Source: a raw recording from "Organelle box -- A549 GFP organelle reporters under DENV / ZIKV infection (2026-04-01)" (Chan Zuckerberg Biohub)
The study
Live human A549 lung adenocarcinoma cells, each well carrying one GFP-tagged organelle marker, were imaged in 3D on a spinning-disk confocal, uninfected or after adding Dengue or Zika virus, with two replicate wells each. The collection lets organelles and cell shape be compared between conditions over time.

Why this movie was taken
It is one of 17 Zika fields with the SEC61B (endoplasmic reticulum) marker, from well A5, and was not chosen for what it shows. Left panel: meant for the GFP-SEC61B maximum projection, but GFP was not recorded in any of the four frames, so its blackness says nothing about the cells. Right panel: label-free phase, one plane of a volume reconstructed from brightfield. Frames are at 0, 6, 12 and 18 h after the first; scale 0.352 µm per pixel, so each panel is about 210 µm wide. Virus was added a few hours before filming; exact time and dose are not given. No channel reports which cells are infected. Cells may move, divide or detach unseen between frames, and material outside the plane is missed. Drift and focus were not corrected. Fields of one well may overlap and are not independent replicates.

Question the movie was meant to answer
Do the number, shape, attachment or internal texture of cells in a Zika-exposed well change over 18 h, and if so, how?

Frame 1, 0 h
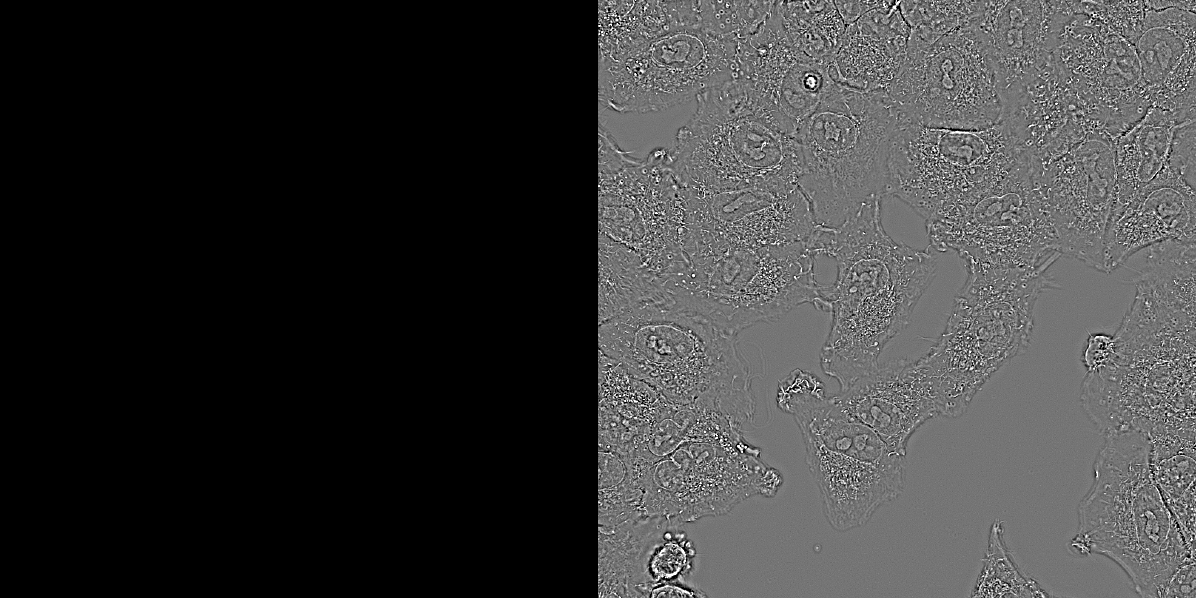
The system is a sheet of A549 cells, a lung epithelial tumour line that spreads flat on its substrate, gripped by adhesions and extended by actin-driven lamellae at its free edges. Zika virus enters such cells by endocytosis, and its RNA is translated and copied on remodelled endoplasmic reticulum. SEC61B belongs to the translocon through which viral and host proteins enter that membrane, but with no GFP recorded, ER remodelling cannot be followed here. Phase contrast, which reflects differences in optical density, can still show whether cells spread, vacuolate, round up or detach.

Hours after exposure, most cells look well attached and structurally intact. They form a nearly continuous sheet above and at the sides of a large bare area, and a chain of cells extends into it; about a fifth of the field is uncovered. Most nuclei are smooth ovals with dense nucleoli, though a cell in the lower-left group has a deeply lobed or multiple nucleus, so irregular nuclei are already present. The cytoplasm around them is packed with granules and short threads, probably mitochondria, lysosomes and lipid droplets. Thin lamellae and folded, ruffle-like tips at free edges suggest active membrane. One cell at the lower left is rounded with blebs, probably dying, though blebbing during division is possible; a second rounded body beside it is cut off by the field edge. So few rounded cells cannot be attributed to Zika, since cultures routinely contain some, and infection is unmarked.

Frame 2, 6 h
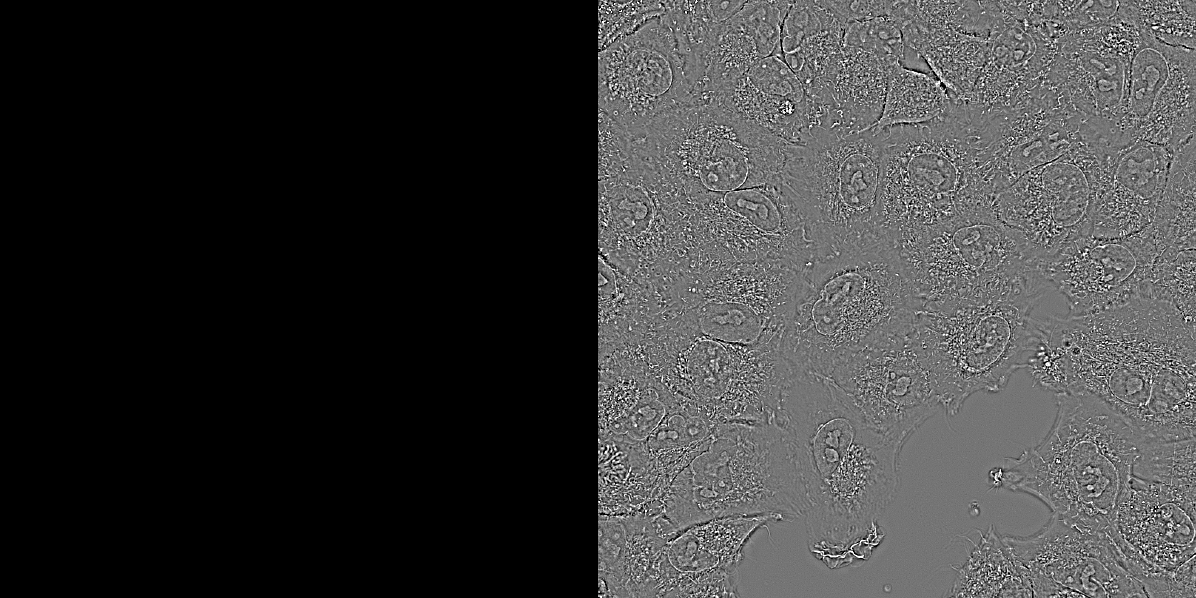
The sheet is closing its gaps, as spreading, migrating epithelial cells do when they have free edge. The chain of cells has merged with its left-hand neighbours, thin lamellae now cover the holes beside it, and cells on the right have advanced to touch it, so the bare share of the field has fallen from about 20% to about 8%. Actin polymerisation against the membrane probably drives this, with new adhesions gripping the substrate. The lowest chain cell now carries a folded ruffle at its tip facing open ground, whereas at 0 h the ruffle in this group lay at its upper left, suggesting that protrusion has been redirected.

Closure is not uniform: near the top, an angular cell has sharp, taut-looking borders beside a small smooth patch, a narrow gap or very thin lamella, so local contraction is possible. The blebbed cell at lower left is no longer recognisable; it may have detached, moved away or re-spread.

At the left edge, one cell has no clear nuclear outline and holds a tight cluster of thick, curved rods, coarser than the threads around them. These are probably chromosomes condensing for mitosis, although thickened mitochondria are possible.

Most nuclei remain smooth, a few are notched or lobed, and widespread rounding or vacuolation is absent. Any infection present has not visibly impaired attachment or spreading, though early replication could be invisible here.

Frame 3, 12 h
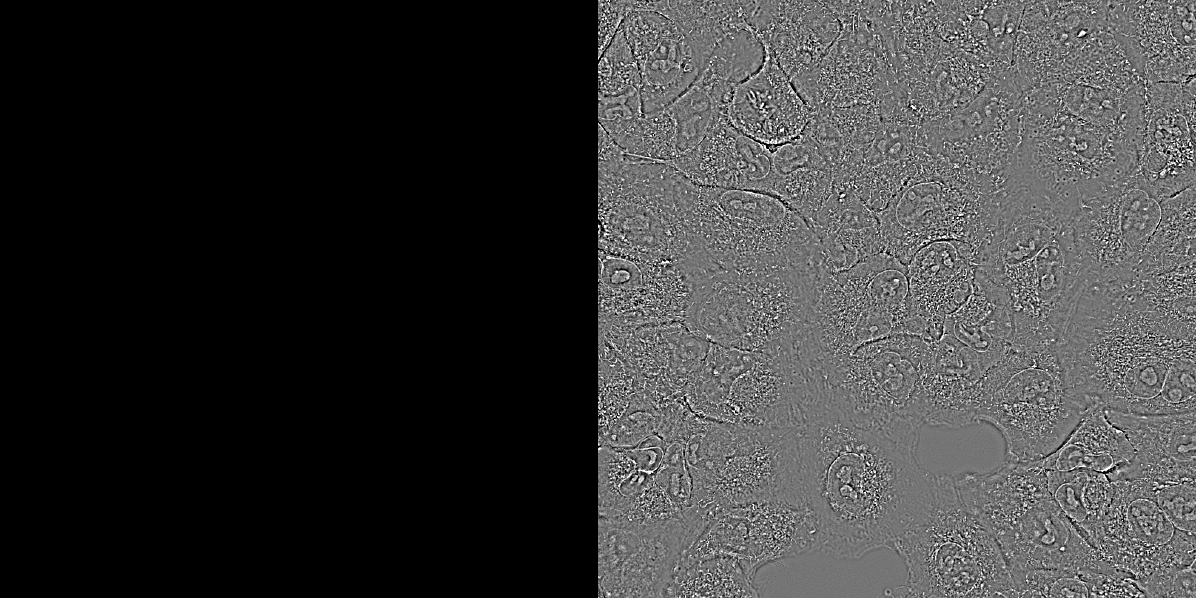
The cells have almost finished sealing the sheet. Cells from both sides now meet across the former bare area, leaving two small pockets, about 2.5% of the field, with smooth, mostly concave edges. Such edges fit tension along an actin cable, or simply lamellae meeting, which phase cannot separate. The folded ruffle is gone, and a cell near its former site has a broad, thin skirt around its nucleus, so strongly directed protrusion has probably given way to general spreading. The smooth patch beside the angular cell near the top is also gone, so any contraction there was transient.

The centre is now packed with smaller, closely abutting cells, suggesting division, crowding or both. At the left edge, small nuclei with sharp outlines and dense nucleoli lie close together where the cell with thick rods was at 6 h; they may be its daughters, though the division itself was not captured. At the upper left, another cell, about 26 µm across, has drawn in to a compact teardrop with a thick contour, short rods inside and no clear nuclear outline. It is probably entering mitosis with condensed chromosomes, although early death is possible.

Most nuclei remain smooth; some of the small, crowded cells have bean-shaped or folded ones. There is no widespread vacuolation or detachment. The population still spreads and probably divides, but this cannot show whether individual cells are infected.

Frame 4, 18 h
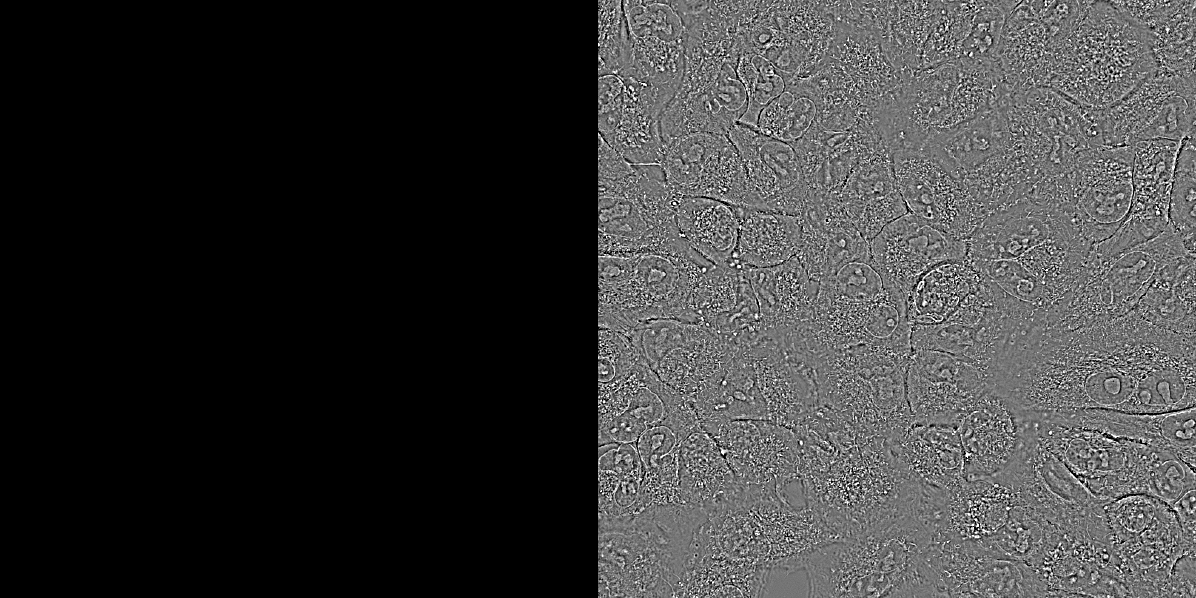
The cells have nearly completed the sheet, with only about 0.2% of the field clearly bare. Cells now cover the central pocket, while the one at the lower edge has shrunk to a remnant. At the lower left of centre a small smooth patch with a sharp border is more clearly outlined than at 12 h; its texture matches the thin lamella that lay there rather than bare substrate, so neighbours have probably drawn their edges around it and no new gap is established.

At the upper left, small abutting cells with clear nuclei occupy the rounded cell's former site. Two are probably its daughters, which favours mitosis over early death, although the division itself was not captured. Further down on the left, two compact granular cells lie side by side where one broad cell with a single clear nucleus lay at 12 h, possibly another division, though crowding could also bring two cells together.

Near the centre, one cell, about 22 µm across, has become compact, with a thick contour and dense, lens-shaped and curved profiles along its rim. Mitotic rounding, crowding or stress could explain it. A few other granular cells lack a clear nuclear outline, which may only reflect the focal plane.

Zika can cause large ER-derived vacuoles in other cells (reviewed in PMC6971992), but widespread vacuolation or detachment is absent here. The population stays adherent and probably proliferative, which does not exclude infection without overt damage.

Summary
A549 cells form an epithelial sheet that fills open space by spreading and migrating, probably driven by actin at free edges, while division adds cells.

At 0 h, well-attached cells surrounded a large bare area, about 20% of the field, with ruffle-like folds at several free edges and one blebbed, possibly dying cell at the lower left. By 6 h, lamellae had covered many holes, cells from the right had met the central chain, the bare share was about 8%, and a left-edge cell held thick rods that were probably condensing chromosomes. By 12 h, only two pockets remained (about 2.5%), the free-edge folds had gone, small nuclei occupied the rod cell's site, and an upper-left cell had rounded up with rods inside. By 18 h, small cells occupied its site too, which fits division between frames. The central pocket had closed and the lower one was a remnant (about 0.2%).

The sheet changed from spread cells with free margins to a crowded layer with many small, closely abutting cells. Zika needs the ER for its replication, but without GFP neither ER remodelling nor infection could be followed in this field. In two other Zika-exposed fields, one from this same well, compact bright SEC61B clumps beside nuclei became more frequent by 12–18 h (10–13 per field, against 0–3 at 0 and 6 h apart from one count of 4, and at most 4 at any time in three uninfected fields). That fits the ER clustering into perinuclear replication compartments described in other cell types (PMC10754076, PMC8699624). The well therefore probably contains infected cells, and cells with such clumps looked flat and attached in phase.

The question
Partly answered. Cell number rises: a rough count by eye finds about 30 visible nuclei at 0 h and over 60 at 18 h, although faint nuclei are easily missed and cells entering the field may contribute. Shape changes from free-edged and spread to crowded and angular, mainly between 6 and 18 h. Attachment is maintained: the bare area almost disappears and no widespread rounding appears. Internal texture stays granular around mostly smooth nuclei, with a few lobed or bean-shaped ones from 0 h on and no widespread vacuolation; one compact central cell at 18 h differs. None of this needs Zika: an uninfected field that began equally open (about 18% bare) had closed by 12 h, and two sparser uninfected fields also filled in (41 to 12% and 35 to 4%). Intact attachment is also no evidence against infection, since in other work wild-type A549 cultures kept their confluency for six days after low-dose Zika (PMC7349056). Infection is unmarked here and there is no frame before exposure, so small effects could be missed.

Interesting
1. A large cell at the right appears to keep two adjoining nuclei at 6, 12 and 18 h. Failed cytokinesis or fusion could explain this, but an uninfected field also contains a cell in which SEC61B outlines two large nuclei and a small one. Binucleation is fairly likely, a viral link speculative. Membrane and DNA labels with viral-antigen staining, compared with uninfected wells, would test it.

2. Folded tips mark free edges at 0 and 6 h but are gone by 12 h, as the cells meet. Contact may suppress ruffling; an uninfected field that still had open ground at 18 h kept folded tips there, so elapsed time alone is a weaker explanation. Confidence is moderate. Actin imaging after making a fresh gap in a closed sheet would test this.

3. The compact central cell at 18 h lies where a cell with a clear nucleus lay at 12 h. Its dense curved profiles could reflect mitosis, stress, one cell enclosed by another or, more speculatively, ER gathered into bodies at the rim: one cell in another Zika-exposed field had large bright SEC61B bodies around its edge at 18 h, though it looked less striking in phase. Identity and cause are uncertain. Minute-scale volumes with DNA, membrane, ER and death markers, then viral-antigen staining, could distinguish these.

